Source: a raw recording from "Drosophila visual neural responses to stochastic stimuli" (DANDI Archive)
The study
The authors alter ion channel expression in single cell types of the fly motion-detection circuit, image neurons in the optic lobe of living flies during visual stimulation, and ask how the timing of excitatory and inhibitory inputs relates to speed tuning. T4 (light edges) and T5 (dark edges) are direction-selective cells.

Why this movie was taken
It is one of many recordings, not chosen for what it shows. By its label this female is a genetic control: a cac RNAi transgene (cac encodes a calcium channel) with no target cell type. Such controls give a comparison for flies with manipulated cells. T4 and T5 express GCaMP6f, brighter when calcium rises; two-photon imaging, 930 nm. Left panel: fluorescence, fixed contrast. Right panel: dF/F against each pixel's 25th percentile in the clip, -32.5% (black) to +534.5% (white), dim pixels damped. The clip is the first 780 of 12762 raw frames, 4 averaged per frame: 195 frames, 0 to 59.69 s, assuming 13 Hz (a series header says 3 Hz). The session included sine-wave gratings, but stimuli and their times in this clip are not stored. Data appear already motion-corrected, so black margins and jumps may occur; stripes or uniform flicker are probably stray stimulus light. Scale and orientation unknown; no structures are labelled.

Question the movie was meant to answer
Where and when, if at all, does calcium change in T4 and T5 cells of a control fly during a visual stimulus session?

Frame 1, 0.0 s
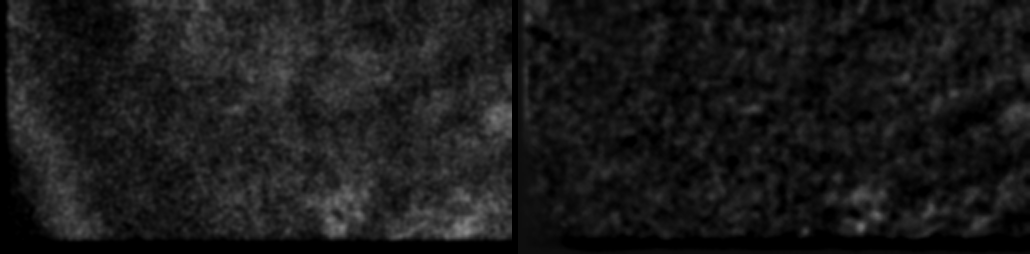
T4 and T5 cells are the fly's first strongly direction-selective neurons. From other work, T4 dendrites in the medulla compare excitatory and inhibitory inputs from neighbouring points in visual space to detect moving light edges, and T5 dendrites in the lobula do the same for dark edges. Both send axons to the lobula plate, where four subtypes terminate in four layers, one per preferred direction. When inputs arrive in the right order, the cell depolarises, voltage-gated calcium channels open and GCaMP6f brightens. Cac is the main presynaptic calcium channel in flies; here the RNAi has no target cell type, so release and input timing should be normal, giving a baseline for manipulated flies.

At the start, most of these processes sit near resting calcium. GCaMP6f shows a faint, grainy neuropil, with a curved band separated from it by a darker gap and a few brighter clumps at the opposite side; these could be layers or groups of terminals, but I can't assign them to T4 or T5. The dF/F is near zero almost everywhere. Only the clumps are slightly raised, probably weak local activity, though photon noise or slight tissue movement could contribute. No coordinated response to motion is visible yet.

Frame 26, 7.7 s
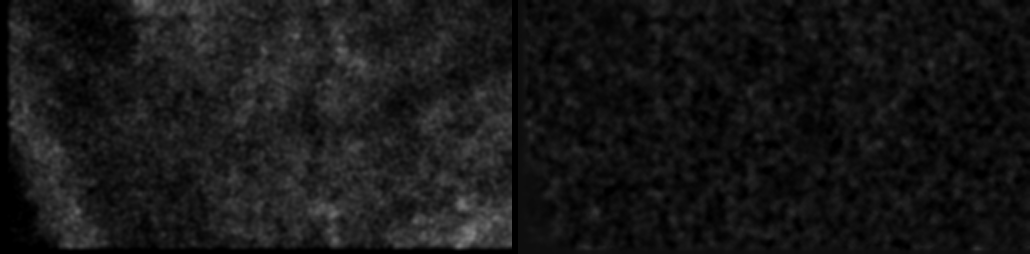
The T4 and T5 cells stay at resting calcium for these eight seconds. By 1.2 s dF/F is close to zero throughout the neuropil, and it remains so, with only scattered grain that never persists in one group of processes. The curved band and the clumps opposite it stay visible in GCaMP6f but not in dF/F, so their brightness is steady: denser processes, more indicator or a higher resting calcium level, which these images cannot separate.

The early rise in the clumps now looks more like displacement than activity, because the tissue sat shifted in the first frame and the signal vanished as it settled, though a brief calcium transient ending before 1.2 s is not excluded.

In other work, T4 and T5 have little spontaneous activity and respond weakly to static scenes. This quiet therefore probably means no effective motion is reaching these cells, perhaps during a blank or static screen, but the stimulus is unknown.

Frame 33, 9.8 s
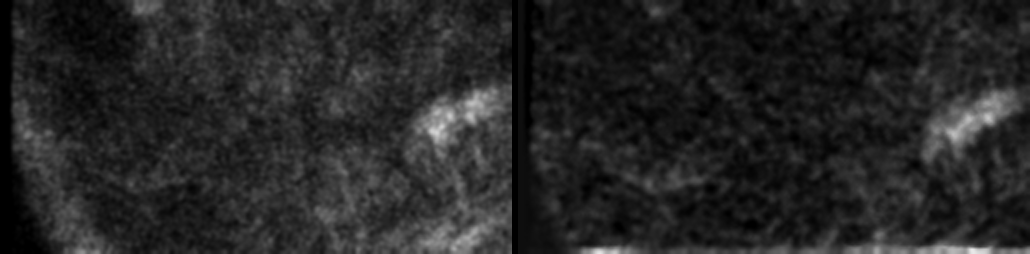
T4 and T5 processes in one narrow layer now switch on, the first clear calcium response in the clip. The layer, on the side near the clumps, was almost invisible in GCaMP6f at rest. It first rises between 8.6 and 9.2 s, climbs steeply by 9.5 s, and by 9.8 s its active stretch has shifted a little along the layer toward the curved band, while most of the neuropil stays near baseline. A fainter arc appears toward the band, and thin strands brighten beside the active layer, probably neurites linked to it.

Such selective recruitment is what motion in one direction would produce if this is a lobula plate layer, where terminals sharing a preferred direction lie together (PMC5582866). The small, ordered shift suggests that the drive itself moves across visual space, but neither layer nor stimulus can be confirmed, and GCaMP6f kinetics smooth the onset. A small frame shift explains the bright lower edge, but hardly a new, growing layer among stationary neighbours.

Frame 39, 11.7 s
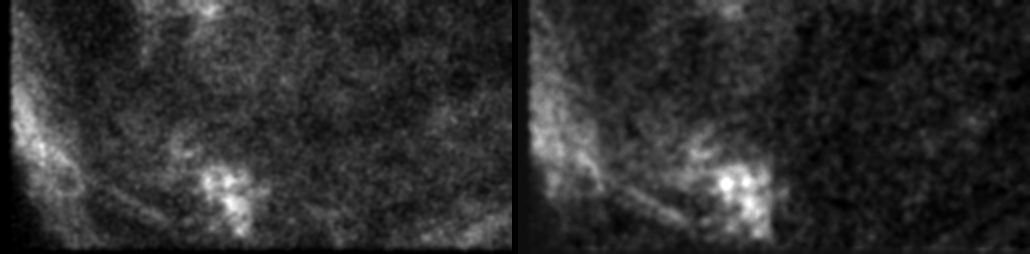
The first layer falls silent and a second group of T4/T5 processes fires, with its activity travelling. Calcium in the layer fades from 9.8 s and is almost at baseline by 10.8 s, so that response lasts only about a second and a half, including GCaMP6f decay.

At 11.1 s, a compact focus between the curved band and the central neuropil brightens, with fine neurites running to it from the band's upper corner. By 11.4 s neighbours further along respond as the first ones dim, and by 11.7 s a still more distant cluster is strongest. T4 and T5 axons keep the map of visual space, so cells firing in turn probably reflect an edge or bar crossing their receptive fields, rather than a full-field grating. The band itself brightens by 11.7 s, and a thin neurite runs from it toward the active cluster. This fits dendrites in the band feeding terminals in the cluster, though neither identity is confirmed. The first layer stays quiet, perhaps because it prefers another direction or views another part of space.

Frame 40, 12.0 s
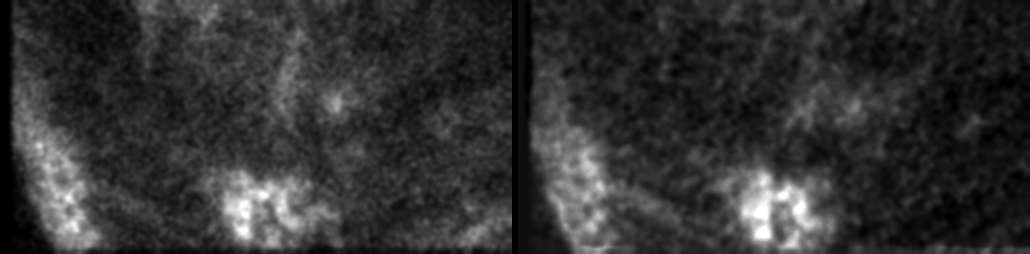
The calcium wave moves on to new T4/T5 processes, and now it can be followed in two places. In the cluster, activity spreads away from the curved band: processes that were quiet just beyond its sharp far edge at 11.7 s are now strongly raised, while those nearest the band fade. Within the band, the upper stretch dims as the stretch nearer the cluster brightens. The lasting clumps barely move, so displacement does not explain this.

Paired shifts are what two retinotopic maps would show if one edge or bar crossed the visual field, the band perhaps holding dendrites and the cluster terminals; this strengthens that reading without identifying either. GCaMP6f decay blurs the trailing side, so the active group looks wider than the cells being driven at this moment.

The neurite between them has dimmed. A faint strand and a small spot in the central neuropil have appeared, possibly neurites of newly recruited cells, but one frame cannot establish this.

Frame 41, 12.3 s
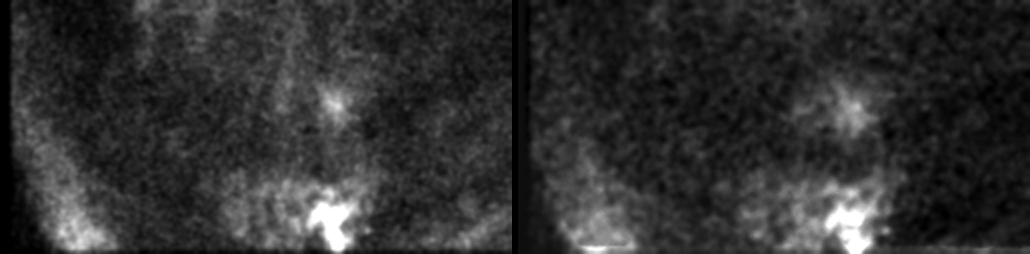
The T4/T5 wave keeps advancing away from the curved band and now concentrates in a small, very bright focus on the far side of the cluster. Processes there were only weakly raised at 12.0 s, while the nearer ones that were brightest have fallen to a modest dF/F within about 0.3 s. Such rapid loss suggests that each cell is driven only briefly, with GCaMP6f decay leaving the dim trail, which again favours an edge or bar passing in sequence over steady drive.

The band has dimmed too, keeping its highest signal near the edge of the field. Its active stretch may be moving out of view, as paired maps would predict, but the thin bright rim there comes from frame shift, so this is weak support.

The spot in the central neuropil persists and has grown into a diffuse patch, so it is a real response, while the strand beside it fades. It may be processes in another layer viewing a similar part of space.

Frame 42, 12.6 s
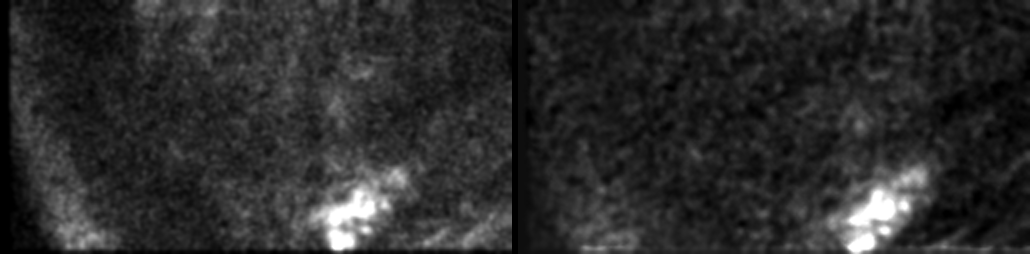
The strongly active T4/T5 processes now form a compact oblique strip, as calcium rises in neighbours farther from the curved band. At 12.3 s the response was concentrated in one focus; at 12.6 s its lower part stays bright while adjoining processes join, with a weaker group at the far tip. The strip reaches the top of the dF/F scale, so its true peak is hidden.

Behind it, the diffuse near side of the cluster has dropped almost to baseline, and the band is nearly quiet too. This continues the advance expected from a passing edge or bar. However, the strip is much brighter and more sharply bounded than the trailing processes, so it may be a separate layer or compartment driven more strongly, rather than simply the next stretch of the same map.

The central patch has shrunk to a faint spot, making it a response of under a second, probably from cells driven only briefly.

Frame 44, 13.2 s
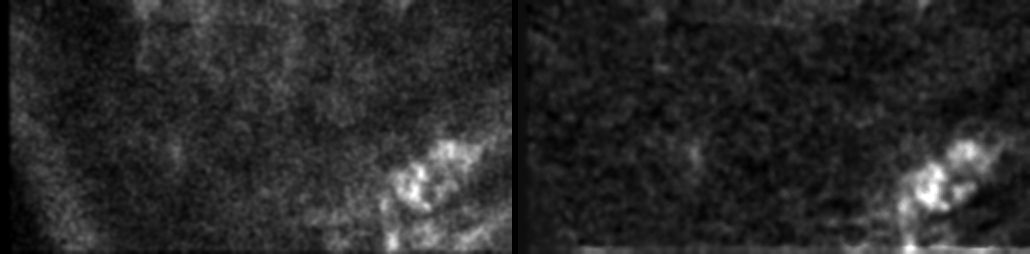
The T4/T5 wave now runs along the oblique strip, recruiting new processes ahead while the earlier ones fall quiet. The lower focus that saturated at 12.6 s has mostly faded by 12.9 s, when a hooked group farther along is brightest. By 13.2 s that group is patchy and dimmer, and another has risen beyond it, toward the far edge of the field. I suggested the strip might be a separate compartment; its sequential activation shows it at least carries its own spatial order, as a lobula plate layer would, and fits a passing edge or bar.

The strongly active area is smaller at 13.2 s, although its peak still reaches the top of the dF/F scale, perhaps because fewer cells are driven hard at this moment or some lie partly outside the focal plane. A thin process joining the strip from below brightens by 12.9 s and persists, probably a neurite of these cells. The curved band is near baseline, while a small spot between it and the central neuropil rises slightly, too faint to interpret.

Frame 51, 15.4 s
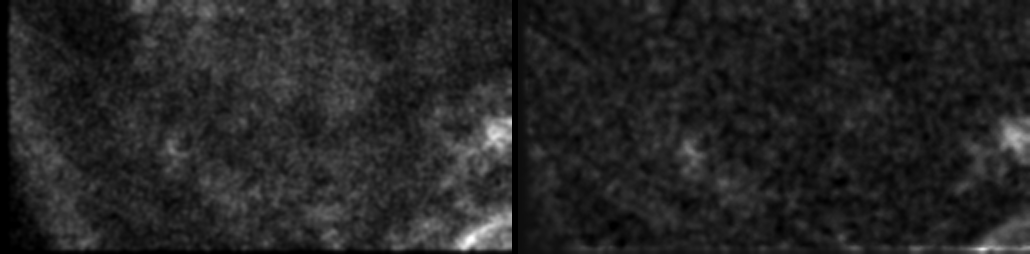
The T4/T5 wave reaches the field's edge along the oblique strip and either stops or passes out of view. By 13.5 s a hooked group there is near the top of the scale, while the group behind it has faded. The hook itself decays through 13.8 and 14.2 s, as expected if its cells were driven briefly. Processes at the field's edge behave differently: raised by 13.5 s, they keep a moderate dF/F until 15.4 s, longer than the earlier cells. Their cells are probably driven again or continuously, perhaps because the moving feature slowed or left their view gradually; activity may also continue outside the field.

The small spot between the curved band and central neuropil persists and by 14.8 s spreads into a weak diagonal patch, so a second group is probably becoming active. An oblique strand near the clumps rises from 13.8 s, peaks at 14.8 s and is still raised at 15.4 s; this probably reflects calcium in a neurite or terminal group that the front has just passed, although the hook blurs at 14.8 s and a focus shift could contribute.

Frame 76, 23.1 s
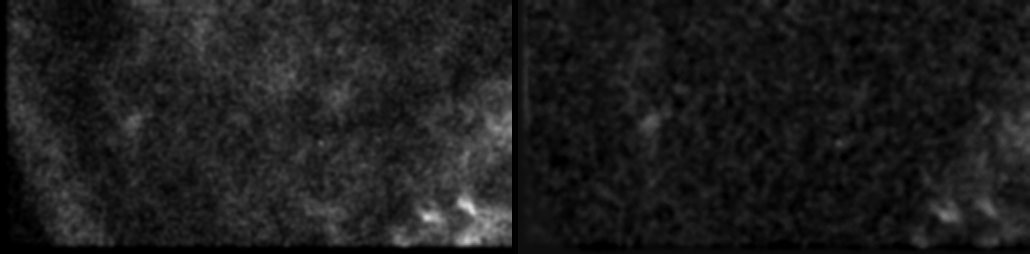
The T4/T5 processes at the field's edge are driven a second time, then hand over to a different group near the clumps. The edge group sinks to about a quarter of its early level by 17.2 s, then jumps back at 17.5 s in the same branched shape as before, so the same cells are probably recruited again. This favours repeated over continuous drive, perhaps from a second edge or another direction of motion. A thin process beside the band's upper end is bright only around 17.2-17.5 s, as the tissue moves in the frame, so a focus change may contribute to both. A faint group on the earlier wave's route follows at 18.2-18.8 s.

The edge group has halved by 19.1 s and reaches baseline only at about 20.6 s. Almost at once, from 20.9 s, calcium rises in compact, hooked processes near the clumps; it is strongest at 21.5-22.2 s and weaker but still present at 23.1 s. The frame sits similarly at 20.6 s, when they were quiet, so displacement alone is unlikely to explain them. They are probably terminals or small arbors viewing another part of space, or preferring another direction.

The central patch fades by 17.8 s; a weak spot nearer the curved band at 23.1 s may be a separate response. The band itself stays quiet, giving no paired shift to support the two-map reading here.

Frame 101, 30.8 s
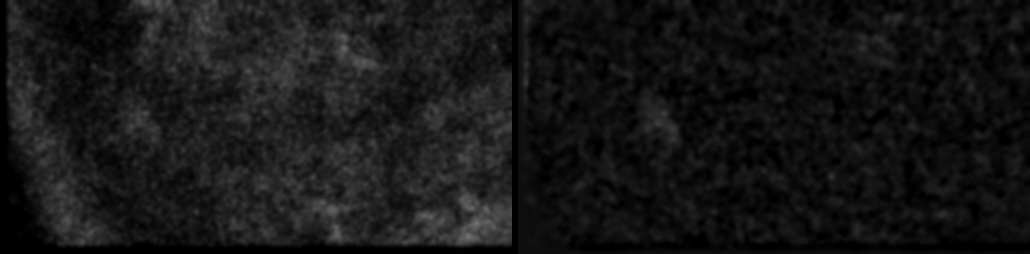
T4 and T5 cells carry a second wave away from the curved band, repeating the route of the 11-14 s wave at about the same pace. At 23.4 s a compact focus beside the band fires, with a thin neurite below it. By 23.7 s a diagonal row is active, by 24.0-24.6 s clusters farther along, and by 25.5 s an oblique strip near the clumps, with the field's edge reached about 25.8 s. The hooked processes stay active throughout. Each group is bright for a second or less, and the whole crossing takes about 2.4 s, which fits a feature crossing a retinotopic map in the same direction as before.

This time the band stays silent as the wave passes; only a weak rise follows, drifting along it between about 25.8 and 29 s. The faint background outside the labelled tissue, probably stray light from the screen, rose around the first wave and falls around this one. So the first feature was probably a light edge and this one a dark edge. T4 prefers light edges and T5 dark edges (PMC5582866), so the band may hold T4 dendrites, while this wave runs through T5 terminals; this is a guess, as neither is identified.

A remnant persists at 27.1 s and little at 29.5 s. At 30.2-30.8 s a weak patch returns where the spot beside the band appeared at 23.1 s, suggesting the same small group is recruited again.

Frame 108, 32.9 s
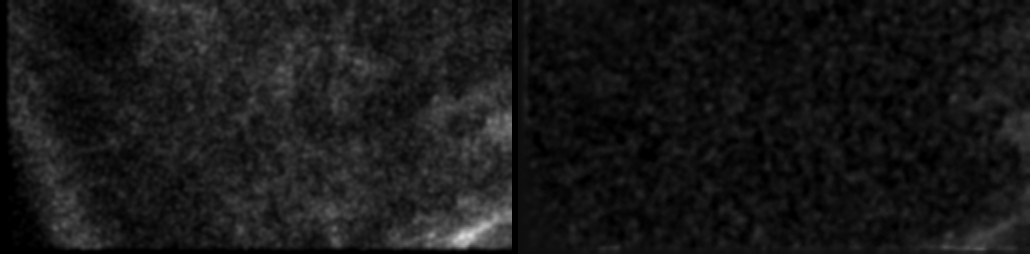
T4 and T5 processes near the clumps begin a new response after about a second of quiet. Calcium first rises at the field's edge at 32.0 s, grows into a short arc by 32.6 s, and by 32.9 s extends as an oblique strip back into the field. A second group, farther along the edge and across a darker gap, joins only at 32.9 s. The neighbouring clump hardly moves, so displacement does not explain the rise.

A strip with a flanking group recalls the arrangement at 25.5 s, so some of the same processes may be driven again. Here the recruitment is gradual and starts at the edge, which fits a moving feature entering these cells' receptive fields, although slowly building drive across the layer would look similar. dF/F stays modest although GCaMP6f is bright, partly because this region already fluoresces strongly at rest.

The small patch beside the band dims by 31.1 s but returns weakly for one frame at 31.7 s, so this group may be recruited intermittently rather than once.

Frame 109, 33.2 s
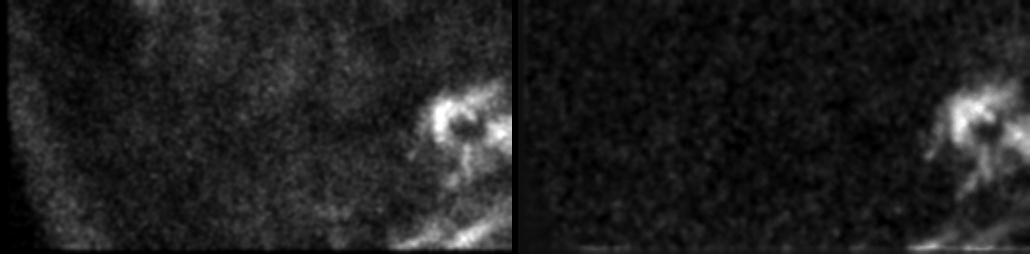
T4 and T5 processes across the darker gap from the strip now fire strongly and almost together. At 32.9 s this flanking group was only weakly raised at the field's edge. By 33.2 s calcium is high through an arch reaching into the field, with the edge patch bright across a dark, unresponsive hollow and thinner branches extending back toward the strip. These are probably terminals with their connecting neurites, and the hollow may hold unlabelled or silent tissue.

The gradual recruitment I described applies to the strip, which is still active at modest dF/F. The arch rises too fast to show an order within one averaged frame, so many cells were probably driven nearly at once, or a moving feature swept them within about 0.3 s. The frame has shifted, producing the bright lower rim, and a change in focus could add to the jump, but the curved band and clumps keep roughly their places. The rest of the neuropil stays near baseline, so the drive is local or selective.

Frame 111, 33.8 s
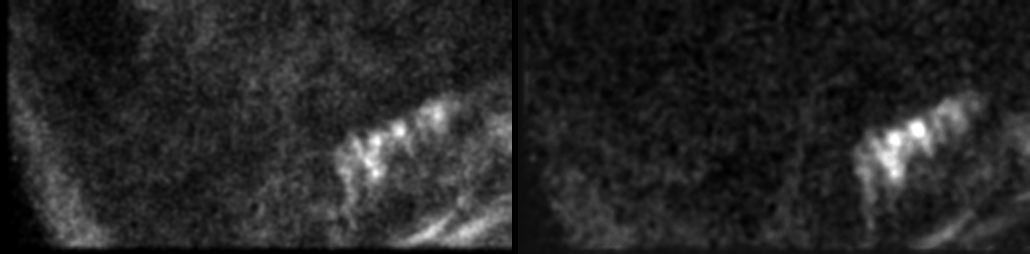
The T4/T5 response travels along the row toward the curved band, and each cell group is active only briefly. At 33.5 s calcium is highest where the arch bends, with weaker foci newly raised ahead. By 33.8 s those leading processes are strongest, with thin branches hanging from them, while the bend and the edge patch behind have dimmed. This ordered spread favours the sweeping feature I offered for the arch over simultaneous drive.

The row breaks into discrete, fairly regular foci, probably neighbouring terminals or small arbors serving adjacent points in visual space. The advance runs opposite to the 11.7–15.4 s wave, so a feature moving the other way is plausible, perhaps driving a subtype with the opposite preference; if this is a different map, its orientation could also differ.

The strip near the clumps stays modestly active. Part of the band's inner side rises faintly by 33.8 s, too diffuse to confirm a paired response.

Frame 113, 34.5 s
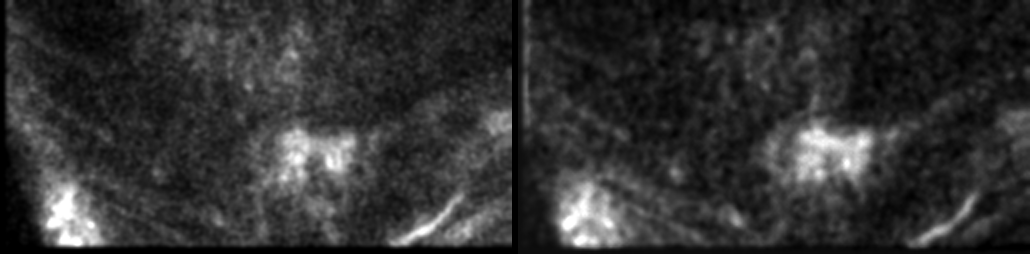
The T4/T5 response continues toward the curved band, and the band now joins it strongly. At 34.2 s calcium converges on the leading processes of the row, which reach the top of the dF/F scale as the trailing foci fade. By 34.5 s this group is dimmer and broader, extending to new processes on the band side.

Meanwhile the band brightens slightly at its edge-of-field end by 34.2 s, then becomes intensely and patchily active there by 34.5 s, so the faint rise at 33.8 s was probably a real beginning. Together these support the two-map reading: in the first wave, band activity seemed to leave through this end, and a feature moving the opposite way should bring it back in here.

Thin strands from the band into the neuropil also brighten, probably neurites of these cells, alongside small spots. A diffuse rise in the upper central neuropil may be weaker recruitment, although a focus change could contribute. Near the clumps, the strip active since 32.0 s returns to baseline by 34.2 s, while a thin fibre beside it brightens steeply, so activity there has passed from one process to its neighbour.

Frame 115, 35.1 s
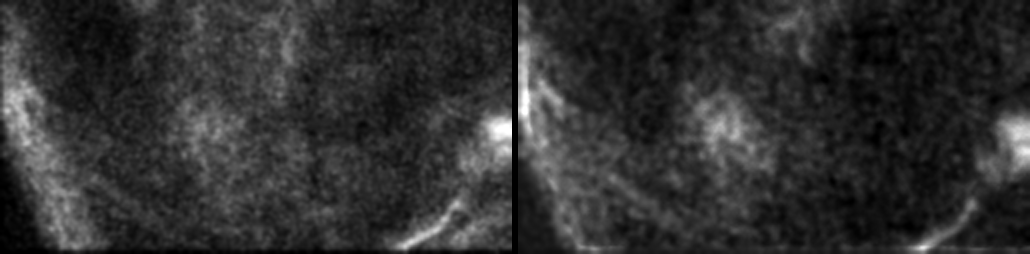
The T4/T5 wave moves on toward the curved band, and activity within the band now travels as well. In the row, calcium collapses in the processes that were strongest at 34.5 s. By 34.8 s, foci nearer the band lead, and by 35.1 s only a diffuse patch farther along remains, with near-baseline tissue behind it. Over the same interval the band's active stretch spreads up from its edge-of-field end, which then dims as the upper stretch rises. This reverses the order in the 11.7–12.3 s wave, strengthening the reading of two linked maps crossed by a feature moving the opposite way.

The patch is weaker and less punctate, perhaps because drive is waning or because a focus change puts these terminals out of plane. Frame shift probably exaggerates the band's bright outer rim, but not its ordered advance.

Separately, the patch at the field's edge that fired with the arch at 33.2 s rises strongly again by 35.1 s, linked by weakly raised processes to the thin fibre near the clumps, which is past its own peak. These processes are thus driven twice within two seconds, perhaps by different parts of the moving feature, while the wave itself has moved far away.

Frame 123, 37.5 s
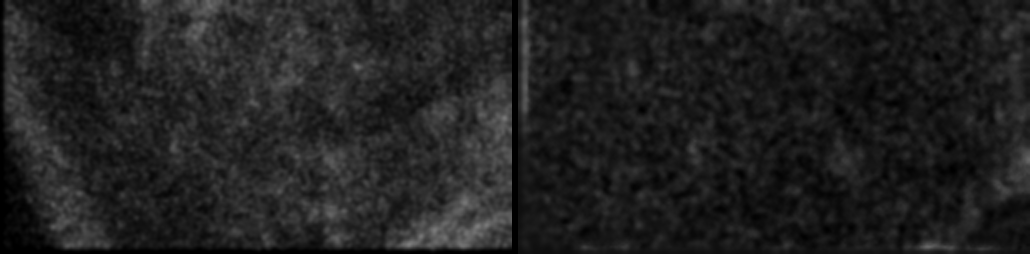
The T4/T5 wave takes one more step toward the curved band and ends, while processes near the clumps go quiet more slowly. At 35.4 s the diffuse patch gives way to a compact, hooked process nearer the band, as the band's own signal fades. By 36.0 s both are near baseline. Their joint ending fits one moving feature leaving both maps, or stopping, though the link is not proven. The thin rim at the band's outer edge remains when the band is silent, so it is confirmed as mostly frame shift.

This wave ran along a narrow arc beside the one used by both outward waves, overlapping it little. Adjacent layers with opposite order fit lobula plate layers 1 and 2, or 3 and 4, which in other work prefer opposite directions (PMC5582866), though these layers are not labelled here.

The thin fibre near the clumps and the edge patch dim by 36.0 s; the patch partly recovers at 36.3 s, keeps two foci at 36.6 s, and little remains by 37.5 s. Each has been active for about three seconds, longer than any group in the wave, so their cells probably receive repeated or prolonged drive. The brief recovery could be renewed input or a small focus change.

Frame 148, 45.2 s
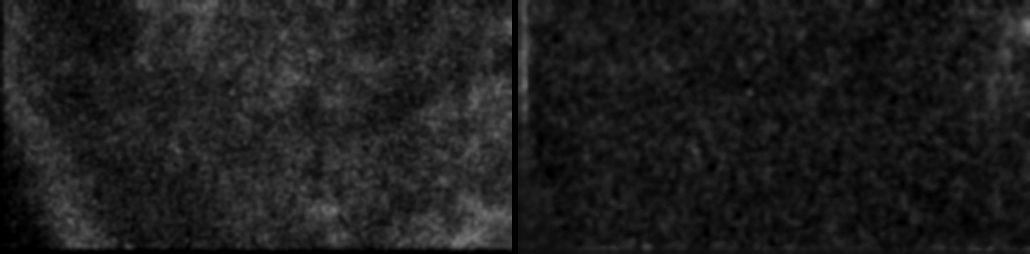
T4 and T5 cells return to resting calcium and stay quiet for about seven seconds, their longest silence since the first responses. The remnant at the field's edge near the clumps is gone by 38.8 s, and neither the band, the central neuropil nor the other processes rise above grain through 44.9 s. The band and clumps remain visible in GCaMP6f, so the cells are in view but probably lack effective motion input. The faint background outside the labelled tissue stays raised throughout, as it did after the first outward wave, probably stray light from a bright, unmoving screen. If so, steady light alone does not drive these cells, as expected of motion detectors.

By 45.2 s, a weak, streaky rise appears in processes along the field's edge opposite the band, farther along from the clumps and strongest at the border. This may be a new response starting, as a feature enters receptive fields of cells lying mostly out of view. However, the clumps change shape in the same frame, so a shift or focus change could contribute; whether the signal grows or moves inward will tell.

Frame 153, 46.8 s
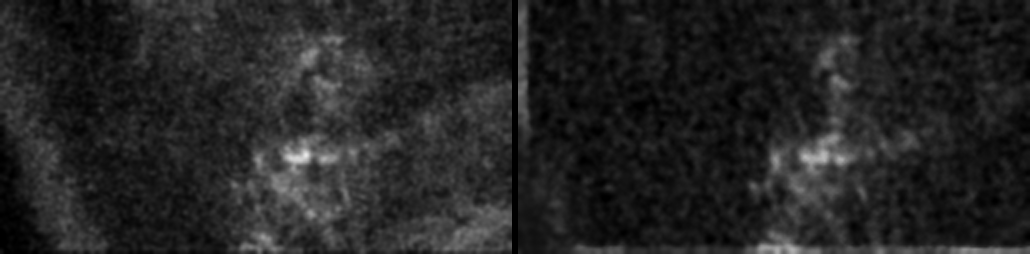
T4 and T5 processes carry a new travelling response, so the weak rise at the field's edge was a real beginning. By 45.5 s calcium is high in a narrow oblique layer at that edge. The active stretch then advances toward the curved band at a fairly even pace, through bead-like foci that are probably neighbouring terminals. It is brightest around 45.8 s, and by 46.8 s has reached the central neuropil, leaving near-baseline tissue behind. Each stretch is active for about a second or less, including GCaMP6f decay, which fits one edge or bar sweeping the receptive fields.

Weaker, diffuse processes between this layer and the clumps' side of the field advance with it. Such a front across depth would fit retinotopic columns crossing several layers, or neurites supplying the layer. A looped group on the opposite side, joined by a thin process, appears only at 46.8 s.

The direction matches the wave toward the band at 33–35 s. The band is still nearly silent, so no paired response is visible yet; the bright lower rim is frame shift.

